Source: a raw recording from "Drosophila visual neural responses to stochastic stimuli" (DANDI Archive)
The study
The authors changed ion channel expression in single cell types of the fly's motion-detection circuit to ask how input timing sets the speed tuning of motion detection. T4 (light edges) and T5 (dark edges) are direction-selective; Mi1 is one of T4's excitatory inputs.

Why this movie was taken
It is one of many recordings, from manipulated and control flies, collected to compare T4/T5 responses to visual stimuli. It was not chosen for what it shows and may be uneventful. This living female has RNAi against the potassium channel slowpoke in Mi1; the cells imaged are T4 and T5, with GCaMP6f (brighter when calcium rises), by two-photon microscopy (930 nm) in the optic lobe. Left: fluorescence, fixed contrast. Right: dF/F against each pixel's 25th percentile, -65.7% (black) to +822.2% (white). The clip covers 0 to 59.69 s in 195 frames, each averaging 4 raw frames (780 of 12762), at a stated 13 Hz (a header says 3 Hz, taken as an error). Stimulus times and scale are not stored. Stripes or uniform flicker are probably stray stimulus light; motion correction can leave jumps and black margins (20 raw frames were moved back). Bleaching is uncorrected; the picture may be rotated or mirrored.

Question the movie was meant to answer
How do T4 and T5 calcium signals behave during a visual-stimulus session when slowpoke is knocked down in Mi1?

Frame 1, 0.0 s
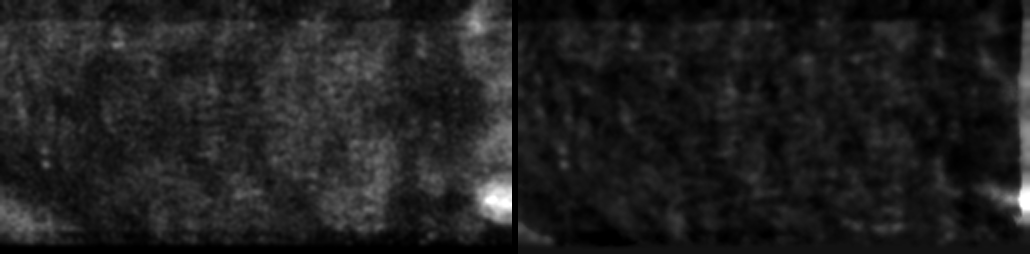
T4 and T5 are the fly's first strongly direction-selective neurons: T4 gathers input in the medulla about light edges, T5 in the lobula about dark ones, and both send axons to the lobula plate, where four layers each represent one direction of motion. T4 compares signals from neighbouring points in space that arrive with different time courses, and Mi1 supplies one of its fast excitatory inputs. Slowpoke is a calcium-activated potassium channel that helps membranes repolarize, so losing it in Mi1 probably reshapes the timing of that input and could shift T4's speed tuning. T5 does not depend directly on Mi1, making it a useful comparison.

At this moment most of the T4/T5 neuropil appears near resting calcium: GCaMP6f gives a faint, grainy signal in broad patches separated by darker zones, and dF/F is low almost everywhere. These patches are probably intermingled fine processes, but the frame cannot assign them to T4, T5 or a particular layer. One compact structure at the tissue border is far brighter, from high calcium, dense expression or both. Its high dF/F is ambiguous, because the whole adjoining edge is raised too, as motion-corrected margins can do.

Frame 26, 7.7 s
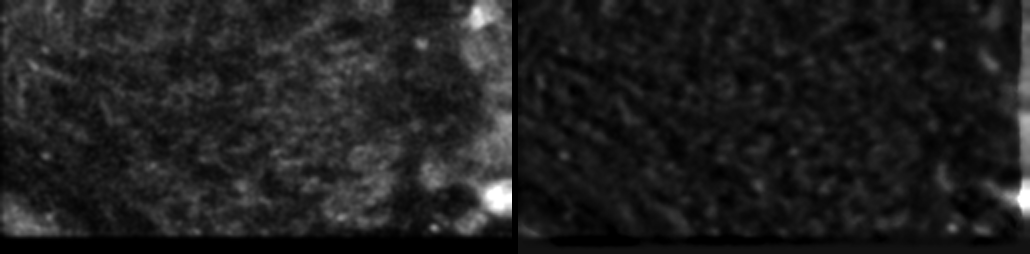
The T4/T5 neuropil stays near resting calcium for these eight seconds: dF/F remains low across the broad patches, and no group of processes brightens and decays together. A moving edge in the preferred direction would normally drive a calcium rise in the T4 or T5 terminals of one layer, so these cells probably received no strong preferred-direction drive, or any response was too weak to rise above the noise. Without stimulus times, this quiet cannot be attributed to slowpoke loss in Mi1.

The compact border structure remains bright throughout. GCaMP6f signals from brief activity usually fade within about a second, so dense expression or sustained high calcium fits better than one transient. Beside it, a dim rounded patch and a small bright spot become clearer around a dark gap, which may be an unlabelled cell or trachea. They appear as the tissue shifts slightly, so a small change in the imaged plane explains them better than new activity.

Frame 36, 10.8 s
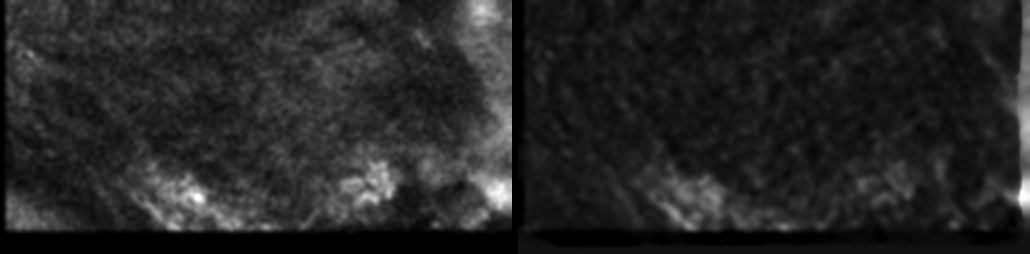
A group of T4/T5 processes has probably just been driven together, the first extended response in this clip. One small neurite on the far side of the neuropil brightens briefly at 9.2–9.8 s, with no neighbours joining. At 10.5 s a row of fine processes along the near edge begins to glow, and by 10.8 s two separate clusters and a thinner strand between them stand out there in both raw fluorescence and dF/F, while the broad central neuropil stays dim. A global light change would not be this selective. The rise within about 0.6 s fits excitatory input opening calcium entry in these cells, and a row of co-active terminals is what motion in one layer's preferred direction could produce. That layer identity, and whether T4 or T5 responded, remains a guess.

The compact border structure looks dimmer and reshaped as the tissue shifts slightly, so brighter processes moving into the plane could contribute. A decay while the tissue holds still would favour calcium. One response without stimulus times cannot reveal an effect of slowpoke knockdown in Mi1.

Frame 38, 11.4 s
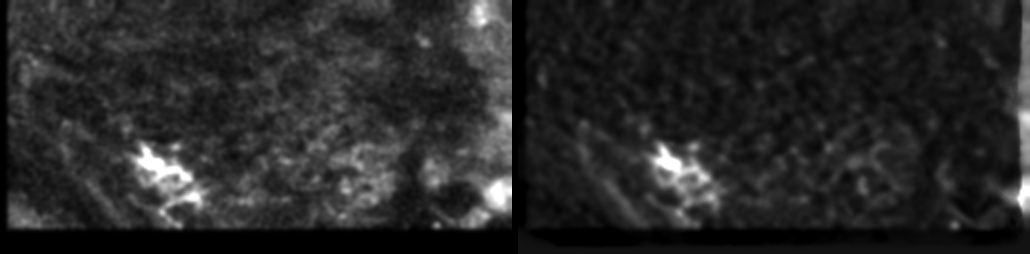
The calcium signal is starting to travel: in both clusters of T4/T5 processes the active zone moves away from the near edge into the neuropil. The brighter cluster rises strongly in fluorescence and dF/F over 0.6 s, resolving into branched strands and swellings around dark gaps, probably varicose neurites or terminals, and its peak shifts inward from 10.8 to 11.1 to 11.4 s. Its neighbour is distinct at 11.1 s and spreads into a weaker mesh by 11.4 s, but that mesh also lies farther from the edge, so the two still advance side by side.

Because neighbouring T4/T5 cells view neighbouring points in space, an edge crossing their receptive fields would recruit them in turn, along two parallel bands that share the retinotopic axis. The border landmarks shift much less than the active zone does, so displacement cannot account for the advance, although small plane changes may still alter the fine strands. Which layers the two bands belong to is unknown.

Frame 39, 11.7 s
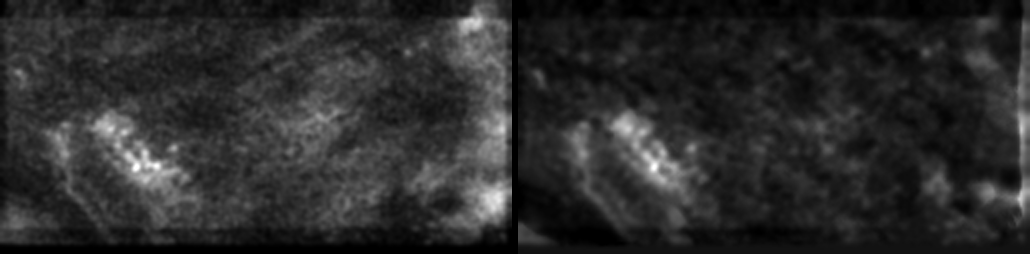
The wave of calcium in the T4/T5 processes has moved on inward. The intense branched patch at 11.4 s gives way within 0.3 s to a longer, dimmer band of small swellings centred farther from the near edge, and the second cluster is also found farther in, as a faint haze. The tissue moves at this step too: the ringed dark gap at the border blurs and the motion-corrected margins shift. The active zone, however, travels several times farther than the border landmarks, so most of its advance is real recruitment of new processes while those behind clear their calcium.

The beaded band resembles neighbouring varicose terminals in one layer, though that is a guess, and its change of shape from strands to beads may owe something to a different plane. A thin strand beside it sharpens into a bent line, probably a neurite bundle whose calcium is rising with the terminals it serves. An edge crossing the retinotopic map remains the best explanation for this ordered progression.

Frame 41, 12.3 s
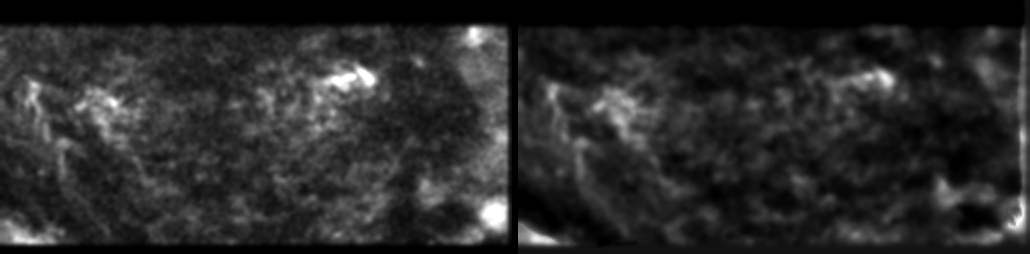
Two bands of T4/T5 processes are carrying the same wave of calcium deeper into the neuropil, side by side. The central patch that glows at 12.0 s is not a new group: it lies on the path of the second cluster, which has been moving inward since 10.8 s. Meanwhile the beaded band fades where it was bright at 11.7 s and stays bright only at its leading end. Cells just passed by the stimulus are probably clearing calcium while the next ones along the retinotopic map are driven.

By 12.3 s part of the central band is intensely bright in fluorescence and dF/F, a compact pair of swellings with a mesh of fine processes beside it, and the first band has advanced to about the same depth. The tissue jumps at this step, and the bent strand beside the first band breaks into pieces, so a plane change may exaggerate the swellings' brightness. Yet both bands have moved well beyond the jump, which keeps a travelling response the better reading.

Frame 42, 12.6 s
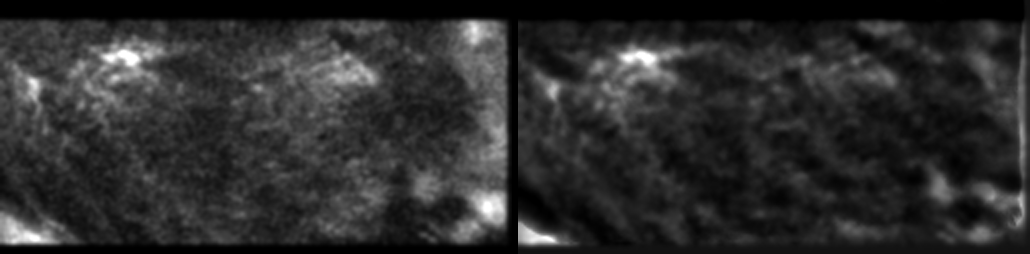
The calcium wave keeps advancing through both bands of T4/T5 processes rather than switching between them. Within 0.3 s two adjoining swellings at the leading, inner end of the first band become intensely bright in fluorescence and dF/F, while the second band loses its compact bright pair and keeps a diffuse glow at nearly the same depth. GCaMP6f can rise and partly decay this fast, so fresh drive to the terminals now under the stimulus and clearance in those just passed are plausible.

The tissue has moved again, and most of the bent strand beside the first band fades, so some of the change in fine structure comes from the plane. The new swellings lie ahead of the patch that was bright at 12.3 s by more than the tissue moved. Both bands stay brighter than the neuropil between them throughout, as expected if one edge is crossing a retinotopic map that the two bands share.

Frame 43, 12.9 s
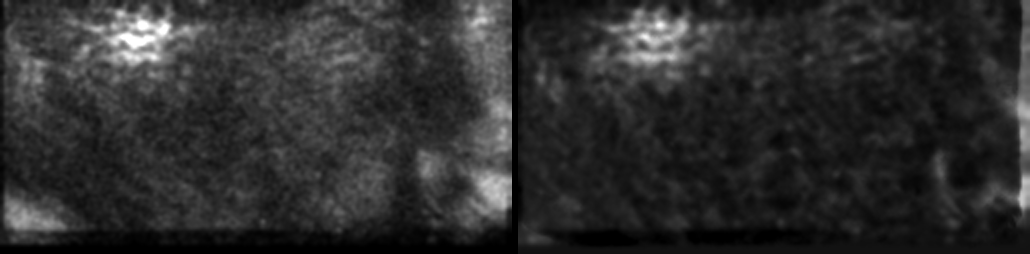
The wave in the T4/T5 processes is nearing the far side of the imaged neuropil, strong in the first band and fading to a weak haze in the central one. At 12.9 s the first band is still by far the brightest neuropil in both fluorescence and dF/F. It has stayed bright, and kept its inward course, through a large jump of the tissue back toward its earlier position, which strengthens the case for real local activity. Continued input or calcium not yet cleared could each sustain the signal over 0.3 s.

The active patch looks like several stacked rows of swellings, but these need not be newly recruited terminals or separate lobula plate layers. The rows have similar shapes, and tissue moving during the four averaged raw frames could print one set of terminals more than once. The compact border structure dims in the same step, so part of the central band's loss may also be displacement or blur rather than calcium clearance.

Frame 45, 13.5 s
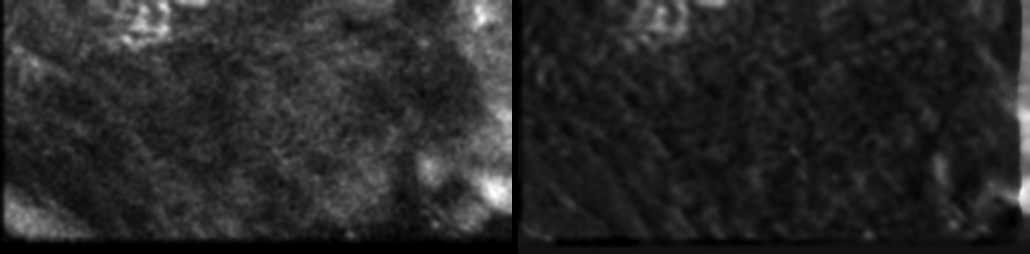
The first wave of calcium has reached the far side of the imaged T4/T5 neuropil and is dying away there, about three seconds after it began at the near edge. At 13.2 s the leading patch is still intensely bright, but by 13.5 s it has dimmed sharply in fluorescence and dF/F while keeping nearly the same place and the same looped outline around dark gaps. At each point along its path the signal stays above half its peak for only about 0.6–0.9 s, so the three-second burst is a relay of brief responses, with each set of processes clearing calcium soon after the stimulus has passed.

Because the patch sits at the limit of the field, the wave may be continuing in processes not imaged here. Some of the loss may still be blur or a small plane change, because the border's dark gap also softens at 13.5 s. At 13.2 s the stacked rows resolve into one branched patch, supporting my suspicion that motion had printed the same terminals repeatedly. Whether slowpoke loss in Mi1 affects this decay can't be judged here.

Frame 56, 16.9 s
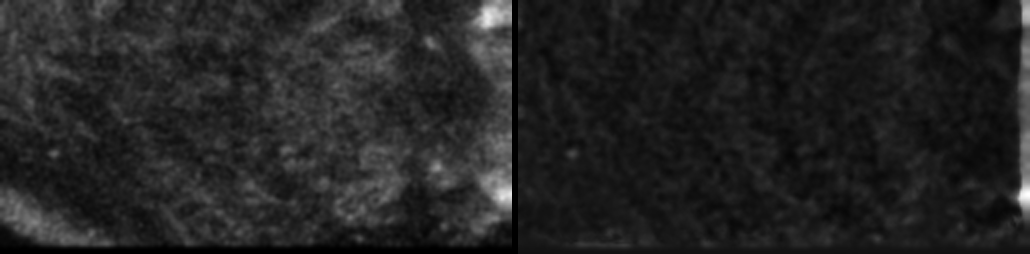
The first wave has passed and the T4/T5 processes are back near resting calcium: the far-side patch reaches rest by 14.2 s and nothing replaces it through 16.9 s. The border landmarks (rounded patch, dark gap and compact structure) look nearly the same at 13.5 and 15.7 s, yet the looped strands have vanished from fluorescence and dF/F, so a plane change explains the loss poorly. Excitatory drive has probably stopped because the stimulus left the part of visual space these cells view.

Even the dimmest tissue keeps a slightly higher, even signal than before the wave. Other flies recorded in this dataset, control genotypes included, show the same step at the same time, so it is probably stray light from a screen that a light edge has left bright. If so, this wave was mainly T4, though that is a guess.

The compact border structure stays bright through most of this quiet and does not follow the burst. At 16.9 s it shrinks as the tissue shifts. A tiny bright point in the neuropil could be one varicosity or a process entering the plane.

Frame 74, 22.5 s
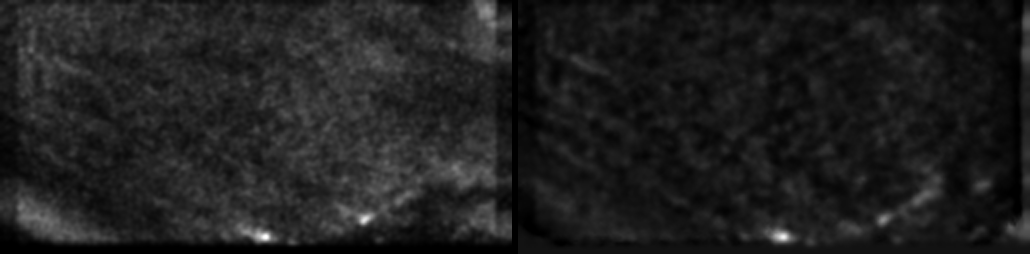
The T4/T5 neuropil stays near resting calcium for about another five seconds, and then a second response probably begins. Through 21.5 s dF/F is low and no group of processes brightens. The rounded patch and dark gap at the border stay recognizable through this period, so the quiet is probably real and the cells received little effective drive. The tiny bright point from 16.9 s fades without recruiting neighbours. By about 18 s the very bright compact structure has been carried out of the field as the motion-corrected margin moves inward, and the raised dF/F along that edge goes with it, so that part was mostly an edge effect, not calcium.

At 22.5 s two compact swellings and a short strand brighten along the near edge of the neuropil, where the first wave also started 12 s earlier, in fluorescence and dF/F. They are probably newly driven terminals. The tissue has also moved sharply (the rounded patch and dark gap are replaced by a sloping boundary), so bright processes entering previously dim pixels could add to the rise in dF/F.

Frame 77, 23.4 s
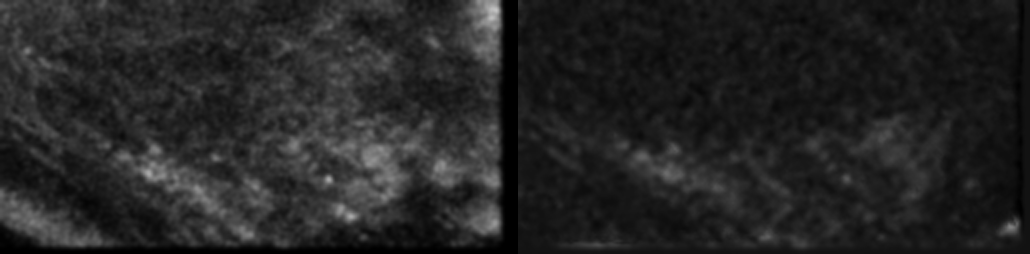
A second wave is now moving through the T4/T5 processes in the same direction as the first. Between 22.5 and 22.8 s looped strands and swellings along the near edge rise steeply in fluorescence and dF/F, which fresh excitatory drive admitting calcium explains better than displacement. The brightest cluster then shifts inward at 23.1 s and again at 23.4 s, dimming to a haze as it goes, so the processes it leaves behind are probably clearing calcium within a second.

A separate oblique band of fine processes becomes clearer in both signals at 23.4 s, beside the path of that cluster. It lies on the band that carried the strongest part of the first wave, so two parallel bands are again being recruited together, as one stimulus crossing a shared retinotopic map would do. The tissue shifts sideways at 23.1 s, and some of the change from strands to rounded patches reflects a different plane. This wave is weaker and uses partly different processes from the first, which could mean other cell types or layers. An effect of slowpoke loss in Mi1 cannot be judged from this sequence.

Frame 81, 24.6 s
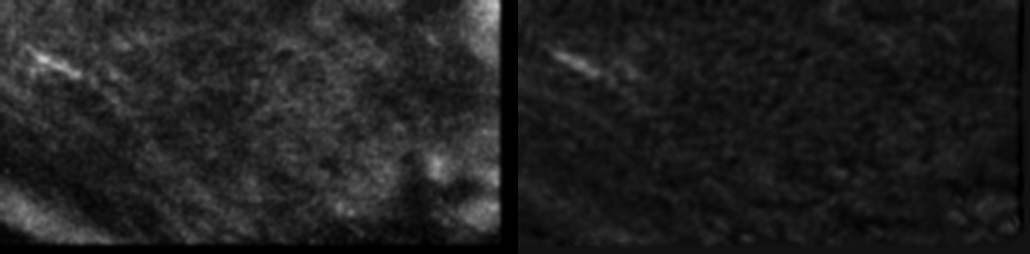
The second wave is still crossing the T4/T5 neuropil, but in fewer and fewer neurites. The central band advances to mid-depth and falls to near rest by about 24.3 s, while the oblique band's strongest signal shifts inward from 23.4 to 23.7 s and then fades. The border landmarks stay recognizable, so calcium clearance behind the moving front explains much of this loss.

At 24.3 s a thin, straight process and a short branched string of swellings brighten abruptly farther along the same course, in fluorescence and dF/F. They are probably the next processes on the retinotopic map to be reached by the stimulus. The straight process, possibly an axon or a tight neurite bundle, remains bright at 24.6 s in nearly the same place, while the branched string mostly fades. That difference suggests separate calcium time courses, and perhaps separate cells. The border's dark gap sharpens at 24.3 s and softens again by 24.6 s, so small plane changes could contribute to the appearance and the fading, though not to the ordered advance.

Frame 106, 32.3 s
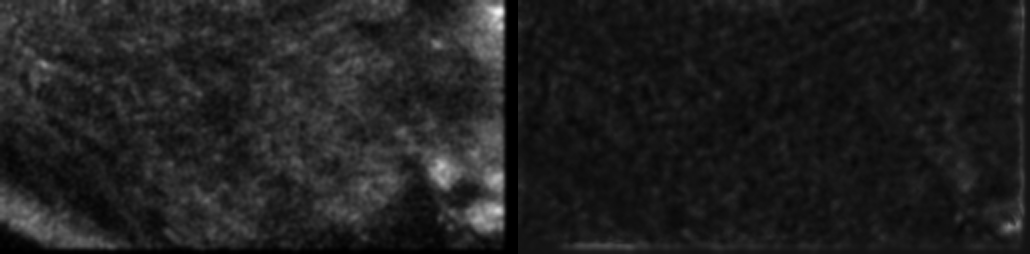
The second wave finishes at the far side of the T4/T5 neuropil, and calcium then stays near rest. At 24.9–25.2 s a short row of strands there brightens in fluorescence and dF/F, the last processes reached, and it is gone by 25.8 s. The straight process loses its strong signal by then too, yet a faint trace and a small bright spot remain at its site through 32.3 s, so the neurite has probably stayed in the plane while its calcium cleared.

The border's rounded patch and dark gap stay recognizable, so the quiet neuropil probably reflects little effective drive. The patch flickers by several percent from frame to frame with no link to the bursts, as the tissue pulses through focus.

As this wave ended, the even signal from the dimmest tissue fell to below its level before the first wave. A dark edge crossing and darkening the screen would produce this, making the second wave mainly T5, which is a guess. The two waves began 12 s apart at the same edge and ran the same way, which suggests repeated stimulus epochs.

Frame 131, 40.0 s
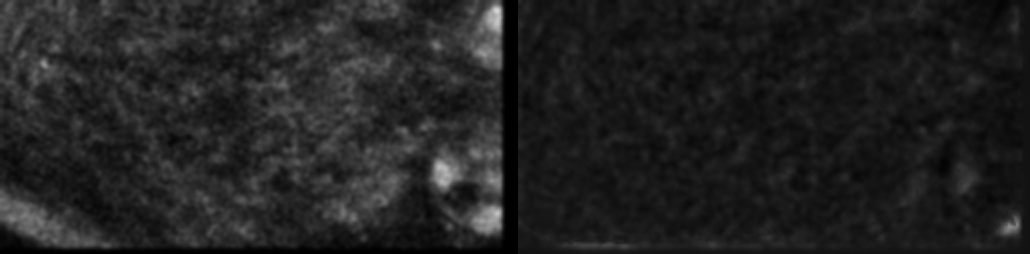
A third wave has crossed the T4/T5 processes in the opposite direction. At 32.6 s strands brighten at the far side of the neuropil; by 33.8 s an oblique cluster at mid-depth and two thin, straight neurites are active; by 34.8 s an irregular row of swellings near the near edge has taken over, in fluorescence and dF/F. Only faint spots remain there at 35.7–36.3 s. The border landmarks hold nearly still throughout, so displacement cannot produce this reversal. Motion in the opposite direction would do so, and it should drive T4/T5 subtypes ending in a different lobula plate layer. The processes active now overlap only weakly with those of the first wave, which fits, although the plane may also differ.

A small neurite on the far side brightens alone at 36.6–37.8 s, near the one that lit up at 9.5 s, perhaps because its cell views another part of the screen. Calcium is then near rest to 40.0 s. The even signal from the dimmest tissue has risen again and stays up, so this was probably another light edge, driving mainly T4.

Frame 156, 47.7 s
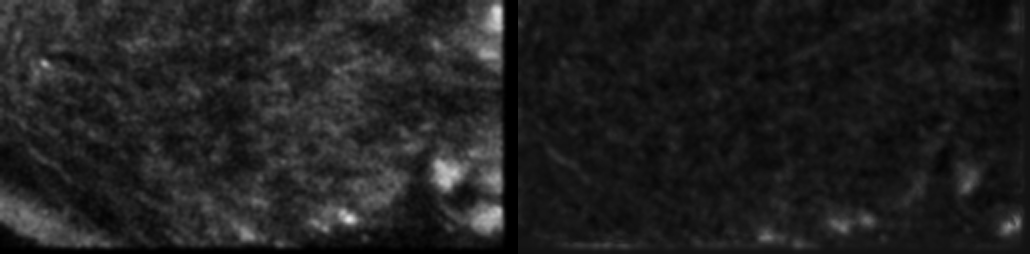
A fourth wave crosses the T4/T5 processes after several seconds near rest, running the same way as the third. At 44.6 s a looped strand brightens at the far side of the neuropil. By 45.2–45.8 s parallel strands somewhat farther along are active. By 46.5 s a hooked, branching neurite with an intense swelling at its tip dominates the interior, with scattered small spots and an oblique strand. By 47.1–47.7 s the hook is gone and several swellings along the near edge are bright in fluorescence and dF/F. This is one ordered sweep over about three seconds, as expected for a stimulus crossing the retinotopic map.

The border's rounded patch and dark gap move little, so a plane change may alter the hook's appearance but not the sweep. The third and fourth waves share a direction but only partly the same processes, as the first and second did. One of each pair could be a light edge driving T4 and the other a dark edge driving T5, which is a guess. The wave began 12 s after the third, so repeated stimulus epochs are now very likely.

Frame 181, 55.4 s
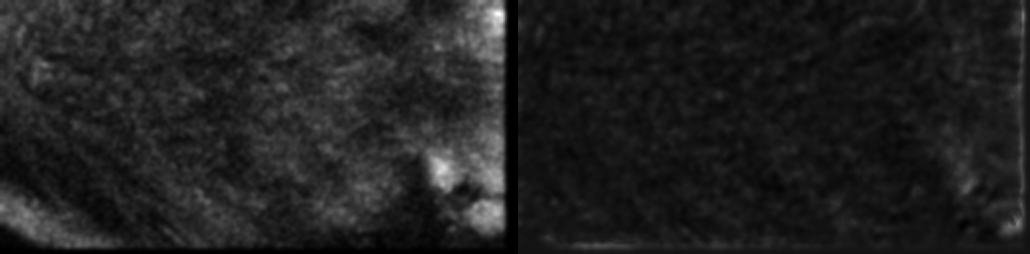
The fourth wave is over: the T4/T5 swellings along the near edge lose almost all their signal by 48.0 s, are at rest by 48.3 s and stay there through 55.4 s. The border's rounded patch stays bright and in place across this step, so defocus explains the loss poorly. Calcium was probably cleared within about 0.6 s, once the stimulus had passed these last cells. The whole wave lasted about 3.5 s, similar to the others.

The border structures flicker from frame to frame through this quiet but show no steady decline and no response matching the neuropil, so small focus changes explain them better than calcium. The even signal from the dimmest tissue falls again as this wave ends, as it did after the second, which fits a dark edge darkening the screen.

If the epochs continue, a fifth wave should begin near 57 s if it again starts at the far side, or nearer 58.5 s if the direction reverses. Either result would leave the effect of slowpoke loss in Mi1 unresolved.

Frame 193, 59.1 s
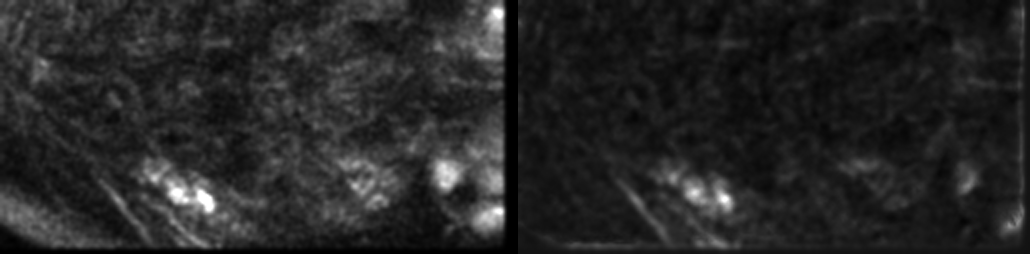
A fifth wave has entered the T4/T5 processes, and it starts at the near edge, as the first and second did, so the direction has reversed again. The neuropil stays near rest through 57.2 s. A small spot brightens near the near edge at 57.8 s, and by 58.5 s a diffuse patch there glows modestly in both fluorescence and dF/F. The border's dark gap and compact structure hold fairly still, so this early glow is good evidence for new calcium entry.

By 59.1 s a row of swellings, probably varicose terminals, is intensely active, two thin parallel neurites beside it brighten, and a second, more central patch rises slightly. This closely repeats the pattern seen at 11.1 s, 48 s earlier: the same two patches at the same depth, with the same neurites alongside. The same cells have probably met the same stimulus again, after four waves that differed in direction or in the processes used. The even signal from the dimmest tissue is rising too, as with the first wave, so a light edge driving T4 is the likeliest cause. Without stimulus times this remains an inference, and it can't show what slowpoke loss in Mi1 does.

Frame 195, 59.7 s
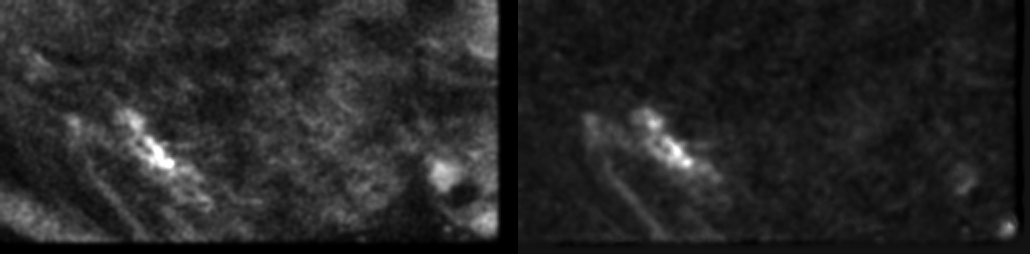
The fifth wave is still under way as the clip ends, and its calcium signal is moving inward along the active row of T4/T5 swellings. At 59.1 s the swellings nearest the edge are brightest. By 59.4 s those toward the interior dominate, and by 59.7 s the outer end has faded to a dim loop in fluorescence and dF/F, while a spot lights up at the inner end of the nearby neurite. The border's dark gap moves much less than the peak does, so terminals are being driven in turn, as a stimulus crossing the retinotopic map would do. The advance matches the first wave step by step, 48 s later, including the bright bent neurite beside the row, so the response is repeatable in the same processes. The swellings also change shape, and small plane changes could contribute to that.

The central patch returns nearly to rest, perhaps partly from defocus. Recurring, local responses show that these cells can still be driven, but slowpoke's role in Mi1 needs stimulus times and comparison across many control flies.

